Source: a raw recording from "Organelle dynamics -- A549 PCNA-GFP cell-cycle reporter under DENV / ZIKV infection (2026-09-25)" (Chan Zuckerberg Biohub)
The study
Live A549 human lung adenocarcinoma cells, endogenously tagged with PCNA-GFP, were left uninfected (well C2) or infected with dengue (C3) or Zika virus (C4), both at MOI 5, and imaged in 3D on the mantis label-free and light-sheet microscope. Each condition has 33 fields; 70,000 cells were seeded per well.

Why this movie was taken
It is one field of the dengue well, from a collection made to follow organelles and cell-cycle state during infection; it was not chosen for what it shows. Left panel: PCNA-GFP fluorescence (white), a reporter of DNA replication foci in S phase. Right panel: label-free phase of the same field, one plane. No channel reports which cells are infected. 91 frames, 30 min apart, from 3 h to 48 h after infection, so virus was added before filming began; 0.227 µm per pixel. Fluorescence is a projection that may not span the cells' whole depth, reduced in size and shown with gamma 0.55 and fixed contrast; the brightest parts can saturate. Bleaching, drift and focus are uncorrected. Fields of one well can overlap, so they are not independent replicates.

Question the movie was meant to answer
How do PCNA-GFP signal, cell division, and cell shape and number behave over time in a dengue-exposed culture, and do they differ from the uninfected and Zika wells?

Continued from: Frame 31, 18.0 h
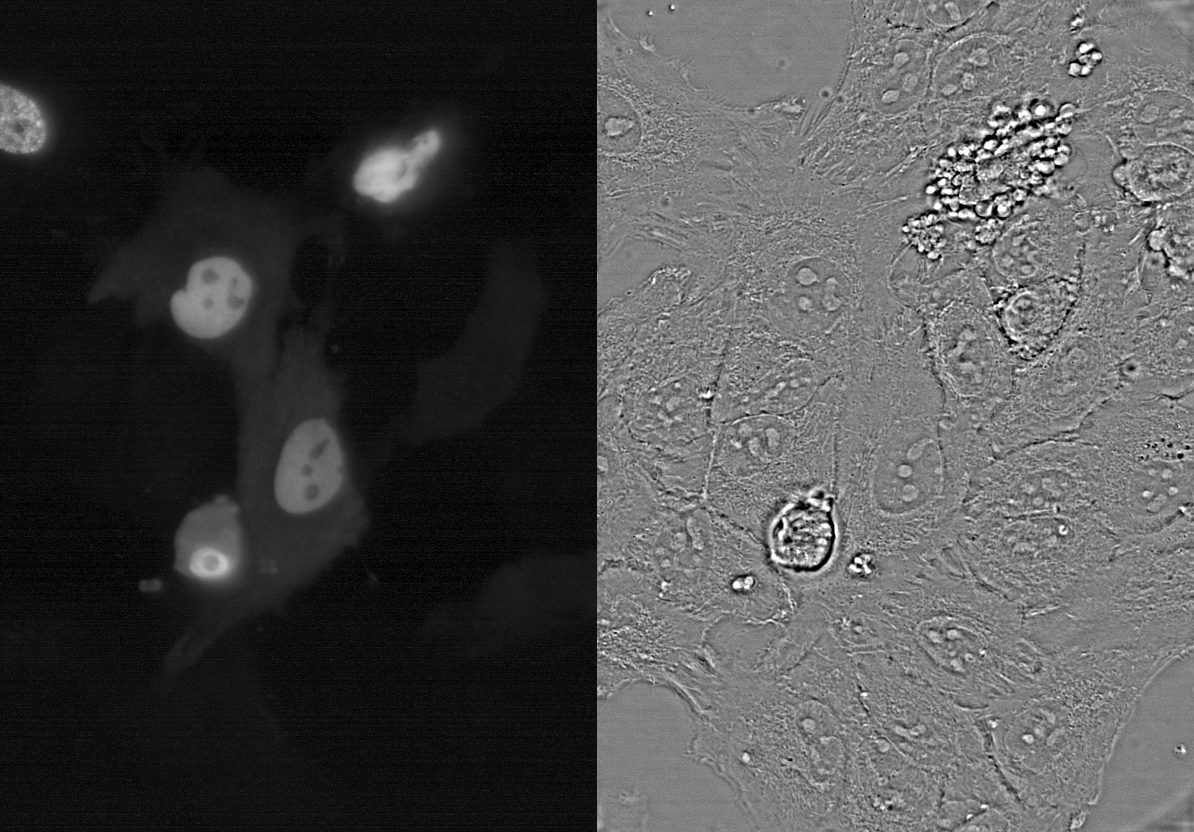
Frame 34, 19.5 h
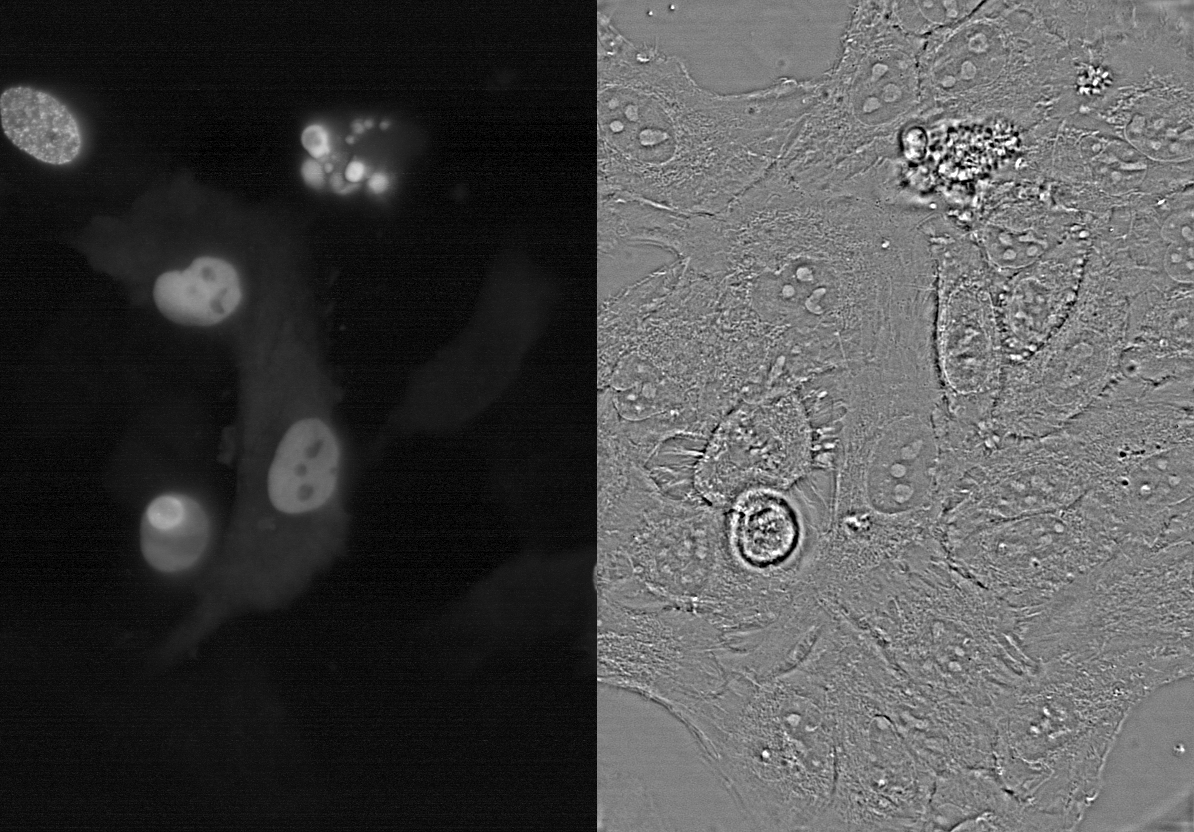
The two dying cells are taking different forms. The former G2 cell breaks into separate PCNA-filled bodies by 19.0 h, and by 19.5 h some are bright throughout while others show a rim, as expected when apoptosis fragments the nucleus and blebs pinch off. The granular cell instead stops blebbing and is a smooth sphere from 18.5 h, with an off-centre, PCNA-rimmed inclusion, probably around condensed chromatin. PCNA still fills its cytoplasm, so its plasma membrane has probably not ruptured. Neither form identifies dengue as the cause.

Directly beside this corpse, a PCNA-dim cell that showed nucleoli at 18.5 h has a granular nucleus by 19.0 h and is pulling in on retraction fibres at 19.5 h, consistent with entry into mitosis. The replicating edge cell now shows its whole nucleus, filled with fine foci, probably early to mid S.

The upper daughter's nuclear notch deepens, perhaps under cytoskeletal pressure. Both daughters, about 15 h old, still lack foci.

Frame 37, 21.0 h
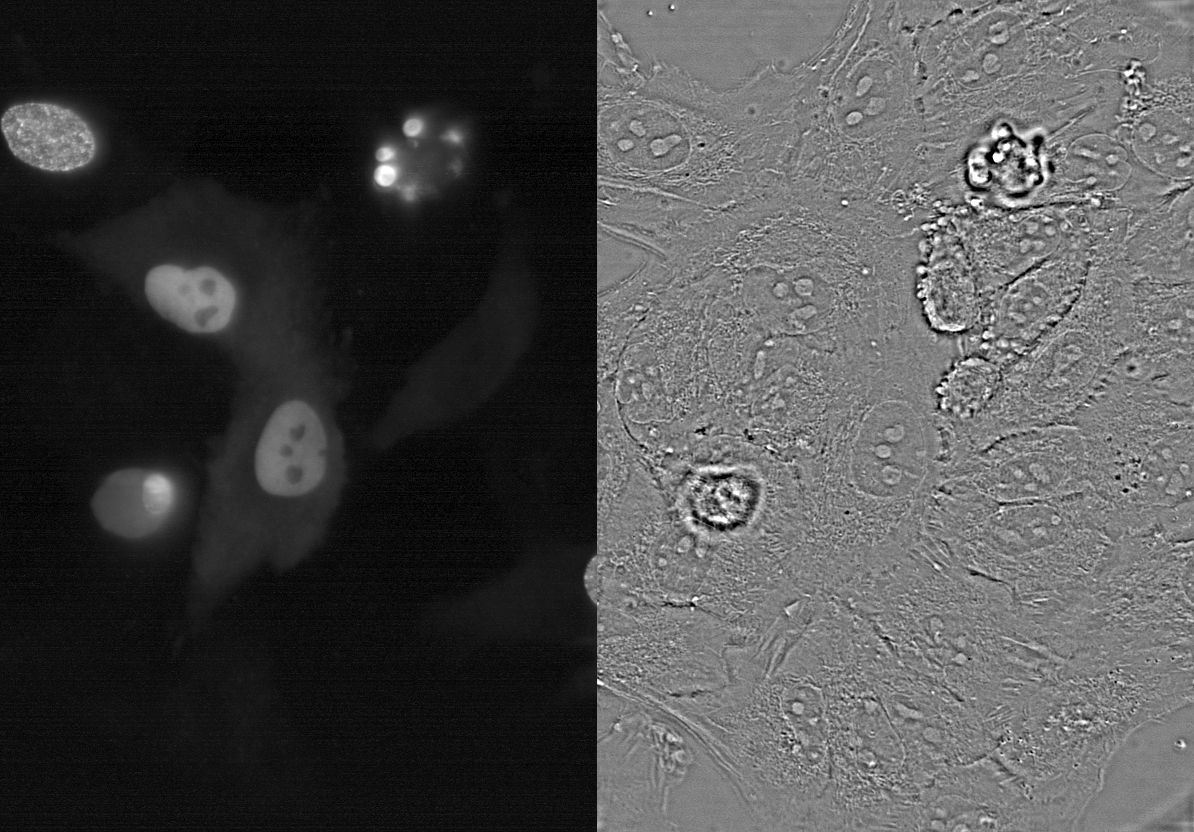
Two PCNA-dim neighbours have divided, so proliferation continues beside the two corpses. One was elongated at 19.5 h, contracted to a smooth oval by 20.0 h, pinched into two lobes by 20.5 h, and became two separating daughters by 21.0 h, with irregular, beaded edges as cortical tension relaxes and they begin to respread.

The cell beside the granular corpse most likely completed the mitosis it was entering. It held condensed, bar-like material at 19.5 h and was flat again by 20.0 h, with granular content where its nucleus had been. By 20.5-21.0 h a nucleus with nucleoli has re-formed on one side of a new cell border, while a second cell curves around the corpse on the other. That cell's nucleus is hidden by the corpse, so the second daughter is inferred. Other cells here also round, divide and reflatten within about half an hour.

The G2 cell's apoptotic bodies draw into a compact cluster, while the granular corpse shifts and its bright inclusion turns to one side. It still holds PCNA outside that inclusion, arguing against full membrane rupture.

The edge cell keeps dense fine foci, so its S phase continues. A PCNA-positive nucleus is entering at the opposite edge, too cropped to stage. The daughters, now about 16.5 h old, still lack foci, and the upper one's notch has become shallower.

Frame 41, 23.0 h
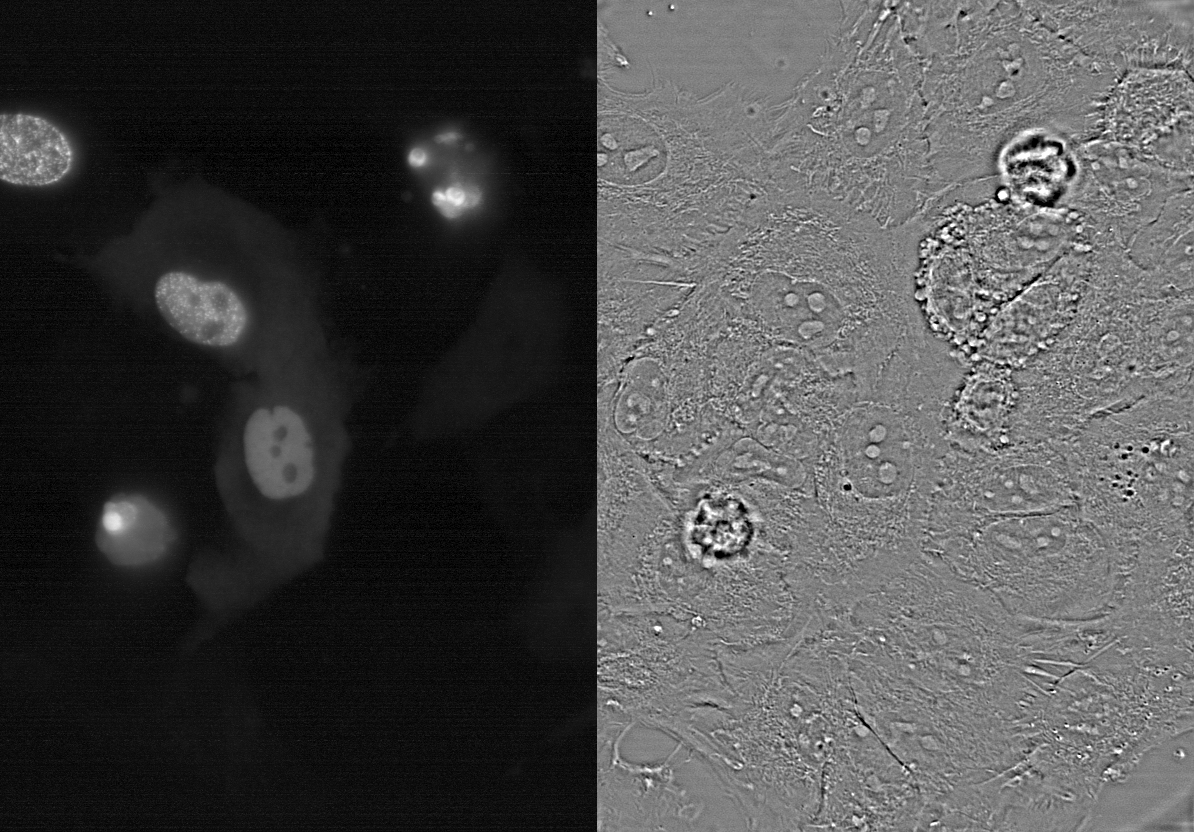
The upper daughter has begun copying its DNA, about 18.5 h after its birth, which confirms that its long smooth-PCNA period was G1. At 22.0 h its nucleus was still even; a few faint specks appear at 22.5 h, and by 23.0 h many fine foci fill the nucleoplasm while sparing the nucleoli. Clamps are probably being loaded at many early origins as CDK activity passes its threshold. Its sister stays smooth, so the pair has lost synchrony; modest inherited differences in CDK inhibitors or growth signals could explain this, and infection need not. The sister's nucleus also gains a small notch.

The edge cell's foci become more distinct and line its rim, suggesting progress toward mid S. The granular corpse's inclusion shrinks to a smaller, brighter spot, probably continuing chromatin compaction, while PCNA still fills the body.

The recently divided PCNA-dim pair respreads unevenly. Near the upper edge, another cell has drawn in on retraction fibres by 23.0 h, possibly entering mitosis.

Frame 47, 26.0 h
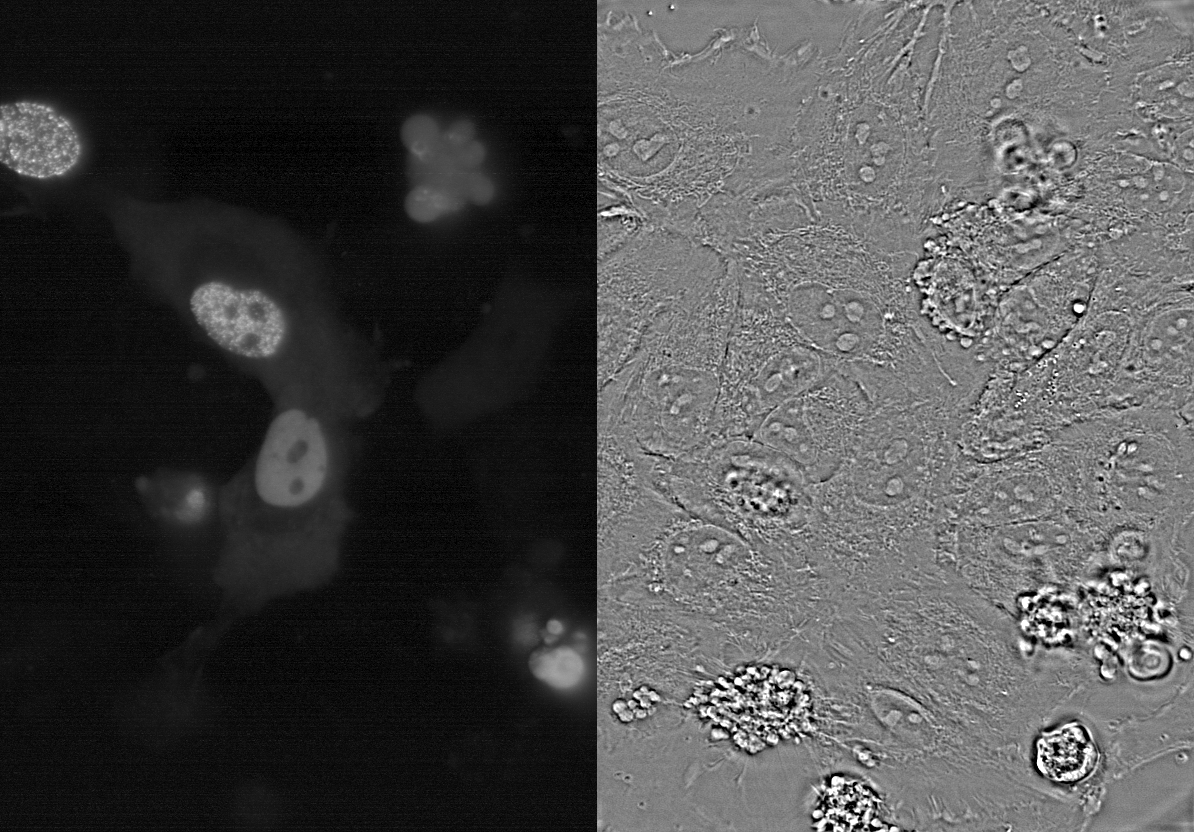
Several PCNA-dim cells are now dying, so death is no longer confined to the two tagged cells. Near the lower border, at least two collapse into blebbed clusters between 24.0 and 24.5 h, and more clusters and a rounded body are present by 26.0 h, with spaces opening in the sheet. A PCNA-bright dying cell also appears at the lower side edge, though it may have drifted in. The timing could fit virus-induced apoptosis after a replication cycle, but light damage is not excluded by this field alone.

Division has not stopped. The cell that drew in near the upper edge at 23.0 h is two granular cells meeting along a straight border by 23.5 h, and both are flat with nucleoli re-forming by 24.0-24.5 h, so it completed mitosis.

The granular corpse resumes blebbing at 23.5 h, balloons, and loses most diffuse PCNA by 24.5 h, leaving a bright remnant; its membrane has probably ruptured (secondary necrosis). The G2 corpse becomes dimmer, swollen spheres.

The upper daughter's foci become stronger and coarser as S phase advances. Her sister, about 21.5 h old, stays smooth, although two nucleoli appear to have fused. The edge cell still replicates.

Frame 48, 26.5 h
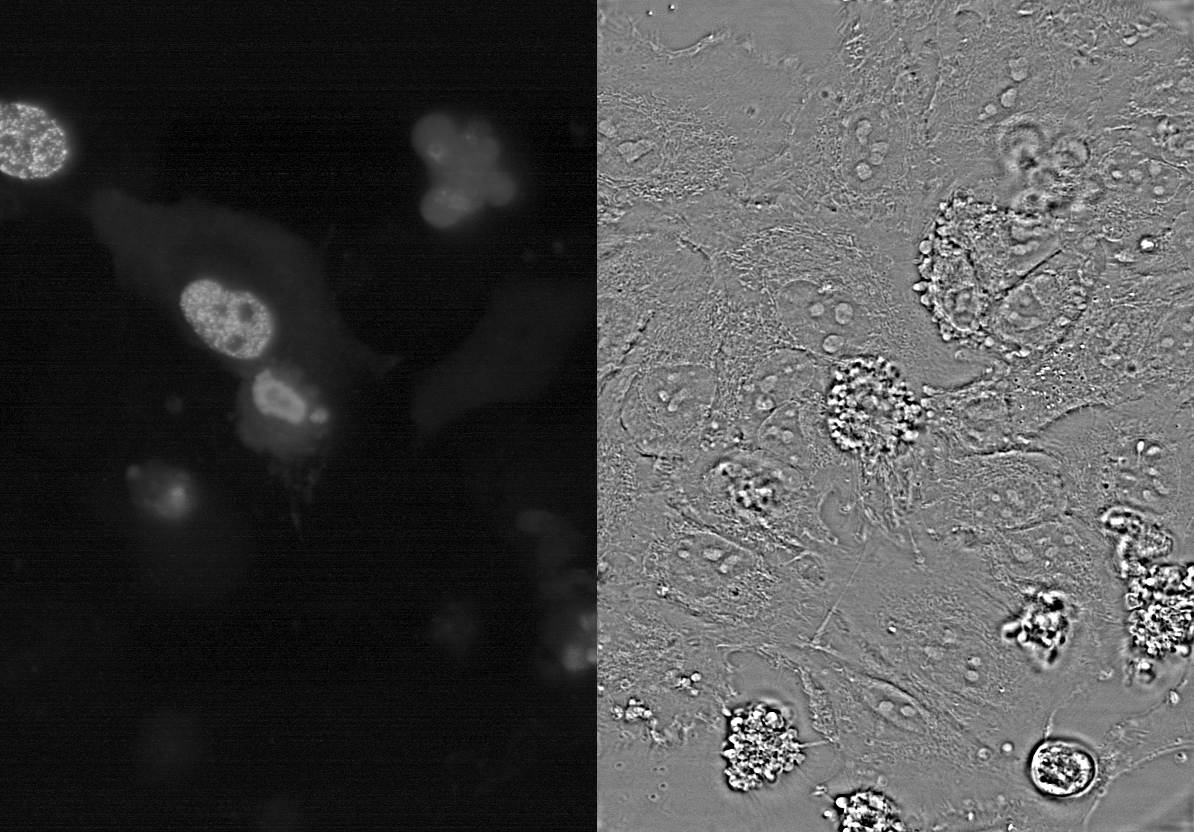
The lower daughter, about 22 h after its birth, is dying in a way that fits apoptosis. At 26.0 h it was flat, with a smooth oval nucleus and two clear nucleoli. Half an hour later it has contracted into a heavily blebbed ball on retraction fibres, probably through caspase-activated actomyosin contraction. Its nucleus is shrunken and creased, yet it still holds most of the PCNA, with a small PCNA-rich body beside it. This argues against mitosis, where envelope breakdown would have spread PCNA through the cell. It showed no S-phase foci at any earlier point, so it probably died in a long G1 or an arrested state. The former G2 cell also died, so death here is not tied to one cell-cycle stage.

Her sister stays flat and keeps replicating, with dense foci, although her nuclear notch has deepened again. Sharing a mother and neighbourhood did not give them the same fate; unequal infection or stress could explain this, but neither is reported. A dying PCNA-dim cell near the lower border contracts into a tighter cluster.

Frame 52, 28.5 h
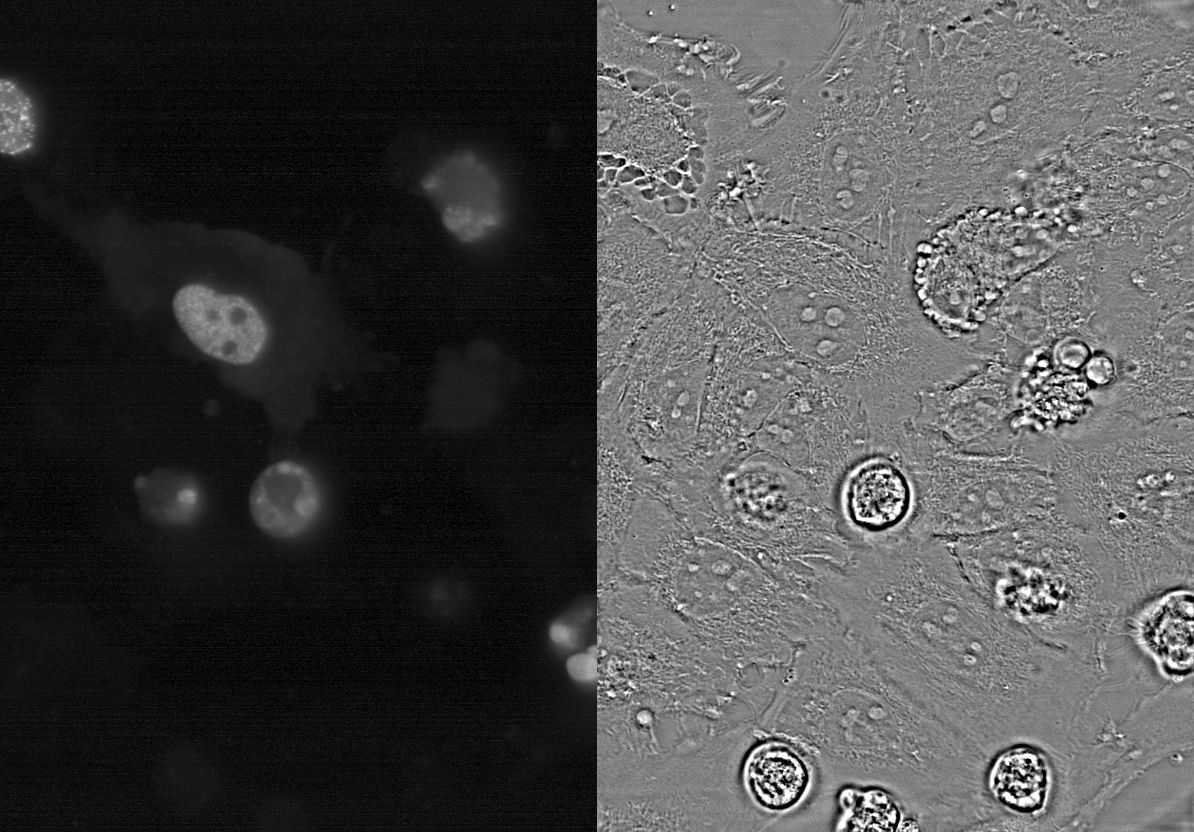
Apoptosis is spreading and advancing along a shared course. The lower daughter's nucleus loses its hold on PCNA: at 27.0 h bright fragments sit amid a PCNA-filled body, which becomes two-lobed at 27.5 h and a smooth sphere with peripheral bright pieces by 28.0 h. Its nuclear barrier has probably failed, while retained PCNA suggests an intact plasma membrane. Two PCNA-dim blebbed corpses also become smooth as blebbing ends. A flat neighbour with faint, whole-cell PCNA-GFP collapses into blebs between 28.0 and 28.5 h.

The replicating edge cell develops a honeycomb of clear, vacuole-like compartments around its margin from 27.5 h, while its nucleus keeps bright foci. This could be stress vacuolation or broad surface blebs; neither proves infection.

The surviving sister extends toward her dead sister's vacated space. Her foci lose contrast about 6 h into S, perhaps at a replication-programme transition, though focus may contribute. Dengue remains a possible cause of death, not an established one.

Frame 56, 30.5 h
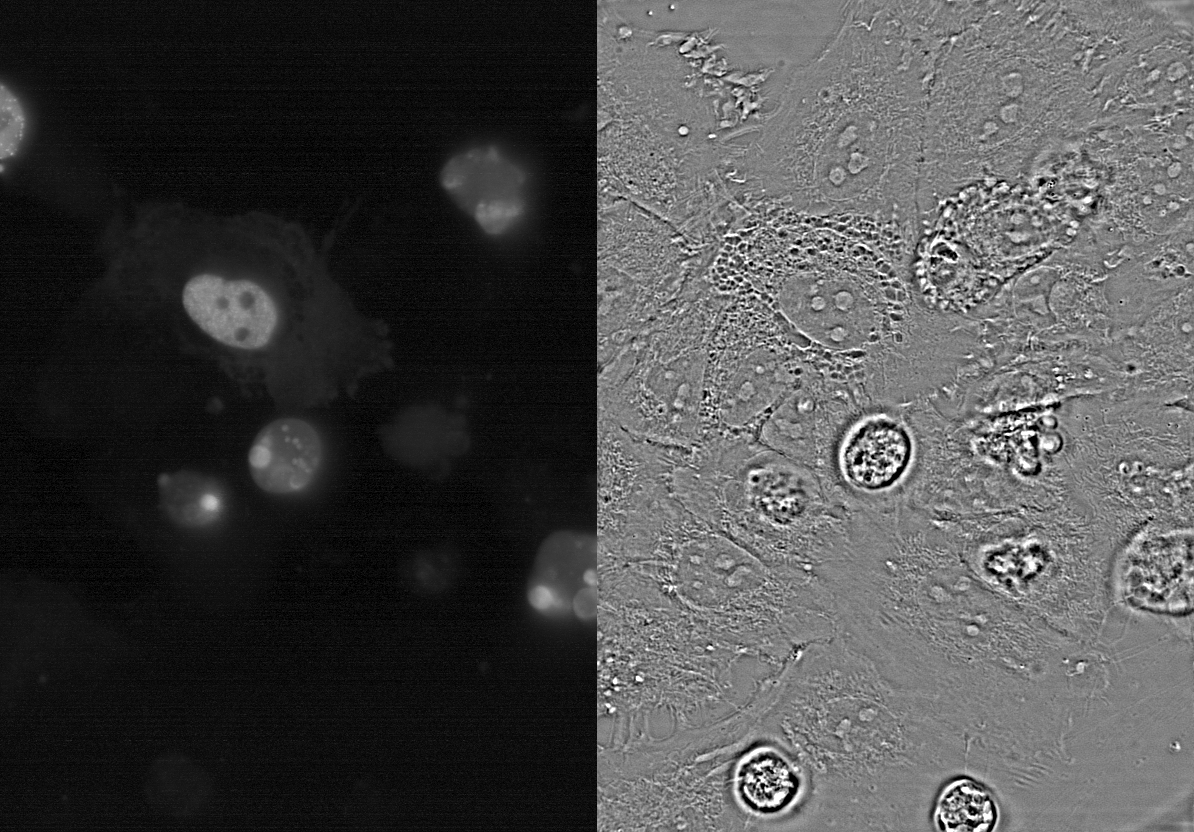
The surviving sister is filling her cytoplasm with vacuoles, the same change seen earlier in the replicating edge cell. Small clear compartments appear on one side of her nucleus at 29.0 h and ring most of it by 30.5 h. Her faint cytoplasmic PCNA develops matching holes from 29.5 h, so these are probably internal compartments that exclude cytosol, making surface blebs less likely. Swollen ER or endosomes could produce them. Zika causes ER-derived vacuoles in other work, but neither their origin nor dengue's role is shown here. The edge cell's visible portion no longer shows its honeycomb, though most of that cell is out of view.

Her nucleus stays intact, with clear nucleoli and only fine PCNA texture about 7.5 h into S. The lost focus contrast persists without obvious late-S rim foci, so replication may be changing programme, slowing or ending.

Her dead sister's PCNA rearranges into one large globule and smaller ones while still filling the sphere, arguing against full membrane rupture.

